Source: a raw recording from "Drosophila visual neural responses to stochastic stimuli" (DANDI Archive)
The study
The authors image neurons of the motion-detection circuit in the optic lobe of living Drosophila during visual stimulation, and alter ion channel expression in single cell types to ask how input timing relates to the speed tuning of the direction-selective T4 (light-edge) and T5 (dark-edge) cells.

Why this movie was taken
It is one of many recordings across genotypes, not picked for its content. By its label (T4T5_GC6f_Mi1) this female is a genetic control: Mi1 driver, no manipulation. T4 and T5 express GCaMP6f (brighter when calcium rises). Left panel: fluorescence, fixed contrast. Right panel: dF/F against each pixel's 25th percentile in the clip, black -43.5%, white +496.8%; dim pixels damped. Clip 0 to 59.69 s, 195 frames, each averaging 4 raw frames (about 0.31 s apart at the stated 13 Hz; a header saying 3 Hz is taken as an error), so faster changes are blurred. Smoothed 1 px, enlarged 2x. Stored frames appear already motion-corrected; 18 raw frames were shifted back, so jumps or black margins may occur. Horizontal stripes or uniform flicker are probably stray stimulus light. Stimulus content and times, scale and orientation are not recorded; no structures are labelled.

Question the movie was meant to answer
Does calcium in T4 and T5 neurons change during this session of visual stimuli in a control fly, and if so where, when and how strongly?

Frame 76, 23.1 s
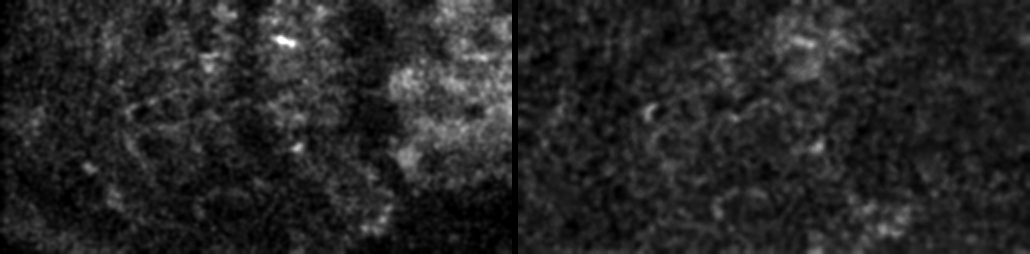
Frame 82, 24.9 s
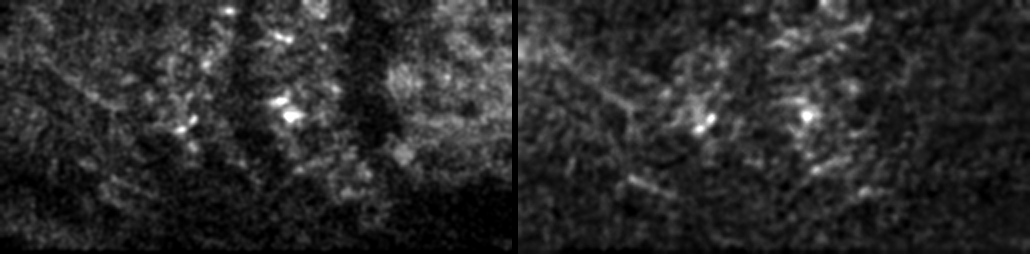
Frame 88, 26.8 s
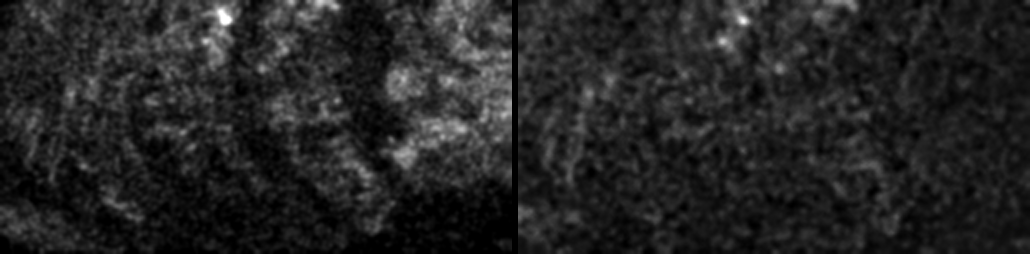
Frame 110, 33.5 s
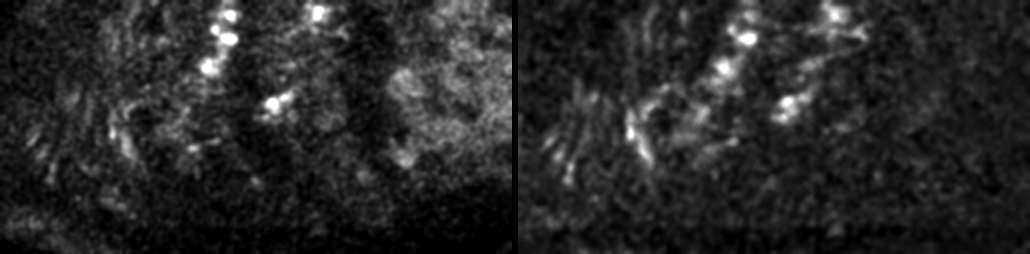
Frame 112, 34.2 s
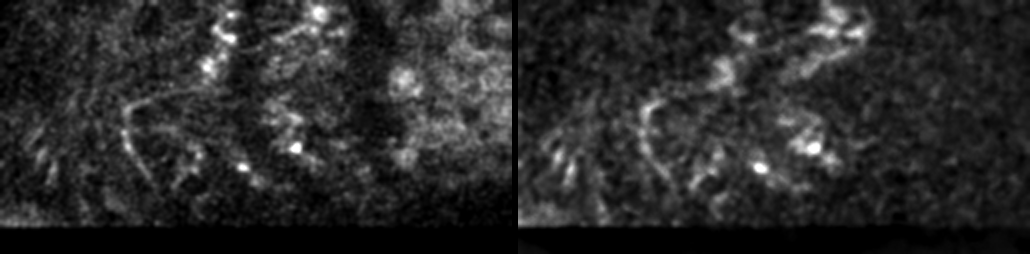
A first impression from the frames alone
A patch that leads the forward sweeps and follows the reversed one, as if out of retinotopic order. Seen: the patch is raised at 22.2-23.7 s, before the second sweep has climbed from the tip to that level, and a patch at nearly the same place is raised at 57.8 s in the fifth episode while activity is still at the tip. In the reversed third episode, a patch there is strongest near 37.2 s, after the sweep has already passed toward the tip. Inference: this mirror order would result if some terminals there view a part of the display that the edge crosses before the tip's columns, or if there are two edges, or if this oblique plane cuts two retinotopic maps. The notes treat these as scattered or out-of-step activity.

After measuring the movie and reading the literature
Early patch is real; mirror order fails once
In a fly's motion-detecting cells one small area lights up before the wave of activity in all three forward episodes, but follows it in only one of two reversed episodes, so a misplaced piece of the visual map is not shown.

T4 cells answer brightening edges and T5 cells dimming ones, and their terminals lie in retinotopic order (established). A moving edge should send a wave along the terminal band. The reader saw a patch that precedes the wave in one direction and follows it in the other.

First, what failed or could not be done. The mirror holds in 1 of 2 matched pairs. Receptive fields, stimulus content and the rest of the session were not available, so the cause is untested.

The early activity is real. After registration the area rises before the expected sweep in 3 of 3 climbing episodes, although episode 5 is a repeat of episode 1. Quiet controls give 0.00. In the descending episodes it follows in episode 3 (lower spot z 14.3) and not in episode 4 (z 0.7; upper spot 0.0). Episode 4 instead gives an in-order response at 45.5 s in the upper spot.

Are the patches one site? The 9.8, 57.8 and 37.1-38 s patterns match (r 0.68-0.83) above most displaced-window nulls. The 21.5-23.2 s pattern does not match the 37.1-38 s one (-0.37), but 23.2-24.2 s matches 35.3-36.3 s (0.60). So the sites overlap in part and change over time. I first took this for separate T4 and T5 spots. That is withdrawn: the brightening pattern at 9.8 s also matches a dimming one at 25.2-26.2 s (0.73).

Two further results speak against one misplaced receptive field. The upper spot peaks before the lower one in both directions. The tail of episode 3 is shared: a spot at y~150 responds at 34.2 s and again at 36.6 s on the same pixels (r 0.94), and the other band is raised too.

Stray light supplies a rough clock: it brightens and dims alternately, with similar onsets in another fly. Early activity falls near the start of climbing crossings and the one late response near the end of a descending crossing. Thus a view of another display part, or a second edge, remains possible, as the reader suggested.

The account I prefer, at about 0.5, is an area of mixed processes seen during crossings longer than the visible sweep. Two edges get 0.25. Averaging over 0.31 s cannot make leads of seconds, but the single plane pools cells and the one-minute excerpt leaves one reversed trial per polarity. Four other movies gave no matching site (0 of 4, weak test). Maps of T4/T5 receptive fields and tuning are known (PMC8769539); what remains new is this one area's timing. The source paper could not be opened.

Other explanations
1. One site with a displaced receptive field (simple mirror): 0.12. For: 3 of 3 A leads, ON lead about 3.6 s and lag about 4.7 s (37.8 v 33.1 s) on similar pixels (r 0.68-0.71). Against: 0 late response in e4; in-order responses at the same spots; within the patch the upper spot precedes the lower in both e2 and e3 (upper peaks 24.6 and 36.3 s, lower 25.8 and 37.8 s), not reversed.
2. Two edges or a second stimulus event: 0.25. For: y~150 is re-excited at 36.6 s; in episode 1 the right third of the band runs to the tip at 9-11 s before the left third climbs at 11-14 s. Against: one stray-light rise per epoch at this resolution; the light level is not an edge position.
3. Broad brightness response in e3: 0.08. For: shared tail and near-common fall. Against: light stays high after the patch falls; does not explain the early rise in e2.
4. Motion, focus, averaging or noise: 0.03. Against: quiet controls 0.00 and the 48 s repeat.
5. Something else: 0.02.

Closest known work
Nearest opened: PMC8769539 (passages). Same: GCaMP6f in T4/T5 terminals, ON and OFF edges, receptive-field centres, retinotopic tuning maps, more than one tuning class in a layer. Differs: no patch whose lead reverses in the passages read. Left as new: one area with unlabelled timing in one fly; no new principle.
PMC5047565 (opened, passages): lobula plate regions shared by or selective for directions; gratings, no sequence timing.
PMC12488493 (opened, passages): retinotopic columns and local preferred directions; no calcium sequence of this kind.
PMC13211874 (opened, passages): C2/C3 suppress T4 responses to full-field ON; background for rival 3.
PMC5582866 (not opened, abstract): T4 ON, T5 OFF, four directional subtypes.

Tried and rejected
My first submission said the 22 s patch agrees with no other and leaned on T4 v T5 spots; a check and the maps of a check do not support that, and it is withdrawn. A library option failed and was replaced. The dark corner was not used as a clock at 33.8-34.8 s (black margin). Light-ramp ends for episodes 1 and 3 (12.0, 35.2 s) are earlier than the trace looks and may be biased by GCaMP scatter; only onsets are used. Other4 gave no light clock. Layers were not assigned.
Could processing produce it? Averaging 4 raw frames blurs 0.31 s, too little for leads and lags of seconds. The first-minute excerpt limits reversed trials to one each. A single plane pools several processes and cannot separate cells. The 25th-percentile baseline rescales rises but does not time them; the 48 s repeat argues against registration jumps.

